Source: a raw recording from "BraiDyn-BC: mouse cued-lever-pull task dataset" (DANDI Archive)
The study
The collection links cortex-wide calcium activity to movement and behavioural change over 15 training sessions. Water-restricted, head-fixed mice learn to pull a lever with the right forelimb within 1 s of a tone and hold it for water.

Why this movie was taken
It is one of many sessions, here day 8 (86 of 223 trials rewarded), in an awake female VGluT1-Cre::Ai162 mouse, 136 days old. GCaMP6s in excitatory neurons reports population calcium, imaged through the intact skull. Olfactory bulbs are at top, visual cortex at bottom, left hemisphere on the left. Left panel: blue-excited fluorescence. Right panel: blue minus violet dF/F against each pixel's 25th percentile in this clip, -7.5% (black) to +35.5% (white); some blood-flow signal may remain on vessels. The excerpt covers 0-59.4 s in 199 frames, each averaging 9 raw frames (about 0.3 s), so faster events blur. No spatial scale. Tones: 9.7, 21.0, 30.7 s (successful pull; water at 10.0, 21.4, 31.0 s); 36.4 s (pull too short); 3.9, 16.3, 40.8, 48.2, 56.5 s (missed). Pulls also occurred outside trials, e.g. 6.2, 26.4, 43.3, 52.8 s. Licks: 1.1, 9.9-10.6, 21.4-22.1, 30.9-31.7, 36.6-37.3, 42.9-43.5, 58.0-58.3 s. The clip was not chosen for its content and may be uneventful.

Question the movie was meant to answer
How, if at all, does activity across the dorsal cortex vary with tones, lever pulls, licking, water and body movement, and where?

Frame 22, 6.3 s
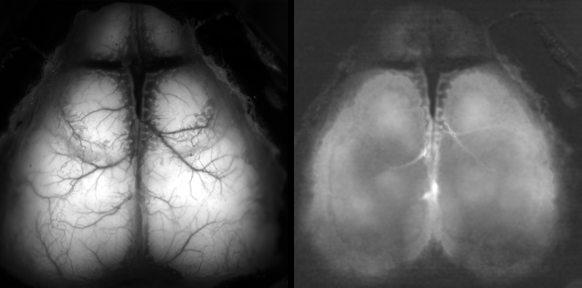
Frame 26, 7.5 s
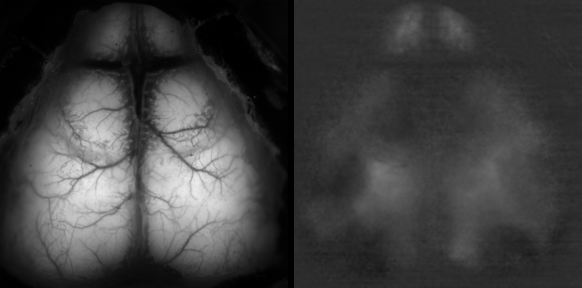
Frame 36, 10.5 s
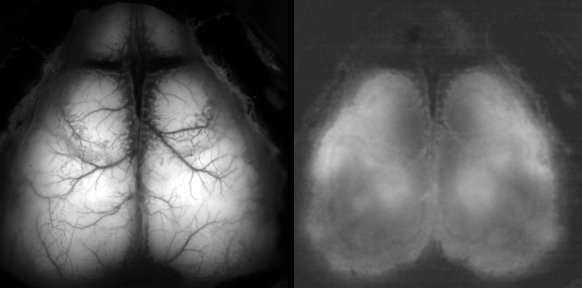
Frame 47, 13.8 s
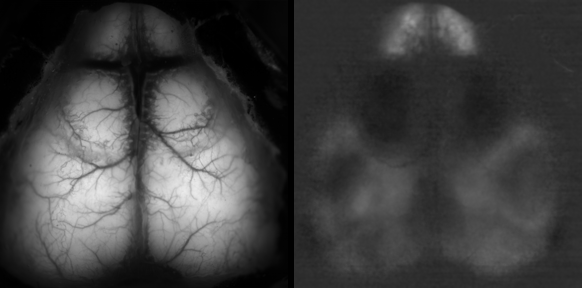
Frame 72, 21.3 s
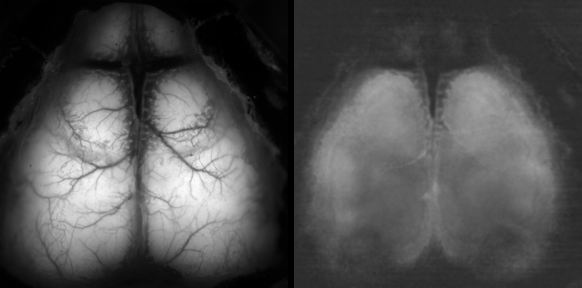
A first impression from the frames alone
Cortical state just before the tone seems to sort hits from misses: missed tones land on rising or raised frontal activity, and two of three rewarded tones land on a deep low. Taken trial by trial, the five missed tones (3.9, 16.3, 40.8, 48.2, 56.5 s) each follow a rise or partial recovery: widespread at 3.6 s, frontal-lateral from 15.6 s, weak frontal-parietal at 40.5 s, medial frontal-lateral by 48.0 s, and strong frontal-lateral at 55.8-56.1 s. The rewarded tones at 9.7 and 30.7 s follow lows at 9.6 and 30.3 s, and the short pull at 36.4 s follows a fading burst. The 21.0 s success, which follows a sustained frontal build-up, is a clear exception. Other work shows that ongoing cortical state and arousal affect detection. My inference is that the mouse may miss tones while its cortex is occupied by an internal, facial or whisking event, so a low could mark readiness rather than disengagement. Nine tones are too few to rule out chance, because lows and rises alternate every few seconds. The weak 40.5 s rise could be classed either way.

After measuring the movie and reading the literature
Tones missed while cortical activity was rising
In this one-minute clip all five tones the mouse ignored came as frontal-side cortical activity was climbing, against one of four tones it answered, but in five other clips climbing was also common before answered tones (13 of 26) as well as missed ones (7 of 10), so the link is unproven and its cause untested.

Untested first: the full 223-trial session, face video, pupil and trial history were not available, so the proposed cause, a cortex occupied by an internal or facial event, remains inference.

Does the state of the cortex just before a tone decide whether the mouse pulls? In this clip anterolateral frontal activity was rising in the last 0.6 s before 5 of 5 missed tones and 1 of 4 answered ones. Raw blue fluorescence shows the same thing, without drift or saturation. Shifting the trace in time gives p=0.02-0.04, and correction over 30 measures p=0.03, so within the clip it is probably more than noise.

The reader's wording still needs narrowing. Level does not sort the trials: two misses occur at low activity, and level differences are not significant. Rises are common, preceding about half of all frames. Three tones fall on frame boundaries; moving them back one frame weakens the effect to p=0.04-0.06, and moving all tones back removes it anterolaterally.

The task explains part of it. A pull postpones the next tone, so 18 of 19 tones in this mouse's two later clips arrive 3.2-4.6 s after the last pull, while activity recovers from its post-pull trough.

Other clips do not settle it. The same mouse a day earlier answered 10 of 10 tones, with frontal activity above its value 1.2 s before in all ten and strongly raised in three. That contradicts the idea that raised frontal activity prevents a pull, although a steep rise in the last 0.6 s was rare there (1 of 10). Only two other clips contain both outcomes. In one, 6 of 8 misses and 2 of 6 answered tones follow any rise; in the other, 1 of 2 and 2 of 3. At the main-clip threshold all five clips give 1 of 10 misses and 4 of 26 answered tones. Anterolateral level is lower before answers in both mixed clips (0.90 SD, p=0.02 uncorrected), which is suggestive only.

The load sensor shows no excess movement before misses.

The source passages read do not compare pre-tone activity by outcome. The general idea is in print: a preprint reports that the phase of cortex-wide dynamics at the cue predicts lever pulling, and Jacobs and colleagues found calmer cortex with slightly lower fluorescence before responses.

Judgement: a real pattern in nine trials, about even between chance and a weak instance of a known state effect, and not shown beyond this clip.

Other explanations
1. Real but weak state effect, low or falling cortex favouring a response (about 40%). For: main-clip slope tests; anterolateral level lower before answers in three clips (0.97, 0.75, 1.32 SD); Jacobs et al.. Against: held-out level p rises to 0.2 one frame earlier and main falls to 0.15 SD, turning negative two and three frames earlier; day 7.
2. A facial, whisking or postural event competes with the lever response (possible cause of 1; about 15%). For: 3.9, 16.3, 56.5 s jump 9-14% within 0.3-0.6 s. Against: 2 s load-sensor bins before misses 1.1 (bin includes the tone), 0.6, 1.4, 0.5, 0.3; before hits 2.3, 0.4, 0.8: no excess. Face video unavailable.
3. Engagement or trial history (about 15%, overlapping): no miss in ten tones on day 7, five of nine on day 8, with the last three tones in main all missed. Not testable here.
4. Phase of a cortical cycle (about 10%, overlapping). In a two-component plane trajectories turn one way in 78-83% of steps, but day 7 hits (56-159 deg) fall within the range of main misses (-42 to 154 deg) except for two at the edges, and main hits lie at 127, -172, -177 deg. My plane is not the published method.
5. Artefact (about 5%): tone leaking into boundary frames could strengthen 3.9 and 40.8 s but not 16.3, 48.2 or 56.5 s. Averaging nine raw frames cannot create a rise before a tone outside the last frame, but hides its exact onset. The one-minute excerpt limits the count to nine tones.

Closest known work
PMC13738511 and arXiv version PMC13746218 (both opened; only abstracts available): in mouse cortex-wide calcium imaging, the phase of a spontaneous rotational mode when a randomly timed cue arrives predicts whether the animal pulls the lever. Same: cued lever pull, cortex-wide calcium, pre-cue state predicts pull or no pull. Differs: phase of a mode found at rest; here slope or level in nine trials. It may use this dataset; the abstract does not say.
PMC7758730 Jacobs et al. 2020 (opened, passages): widefield 3-6 Hz power globally higher before Miss than Choice, with a small significant decrease of mean fluorescence before Choice. Differs: visual task, enforced quiescence, power.
PMC10241512 (opened, passages): baseline facial movement and pupil predict not responding or responding early in an auditory task; electrophysiology.
PMC11016285 (not opened, abstract): arousal and uninstructed movement predict performance states.
Left as new: only the claim that a steep rise in the last 0.6 s matters, which did not repeat. I recalled a widefield paper on low-amplitude state before hits; searches did not return it, so it is a lead only.

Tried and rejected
Levels over one and two frames, slopes over 0.3-1.5 s, rise from recent minimum, six or seven regions: slopes over about 0.6-0.9 s ending at the tone separate most clearly in main; slopes over 1.2-1.5 s do not.
Pooling day 8 with day 7 gave p<0.001 for slope in front and anterolateral cortex, rejected because all misses come from one clip.
Pooling main with mouse 48 and day 2, within clip, gave p=0.001-0.006 for slope; not independent of main. Without main: anterolateral 0.31 SD, p=0.07, and about zero at 0.9 s.
Main-clip thresholds in the other clips. Lateral cortex rises past threshold in 11 of 15 misses and 13 of 30 answered tones, so it is not specific.
Two-component phase plane, no separation.
Dropping two mouse 48 misses near licks or strong movement: held-out level 0.66 SD, p=0.049.
Pre-tone level vs random times, no difference (p=0.15-0.16).

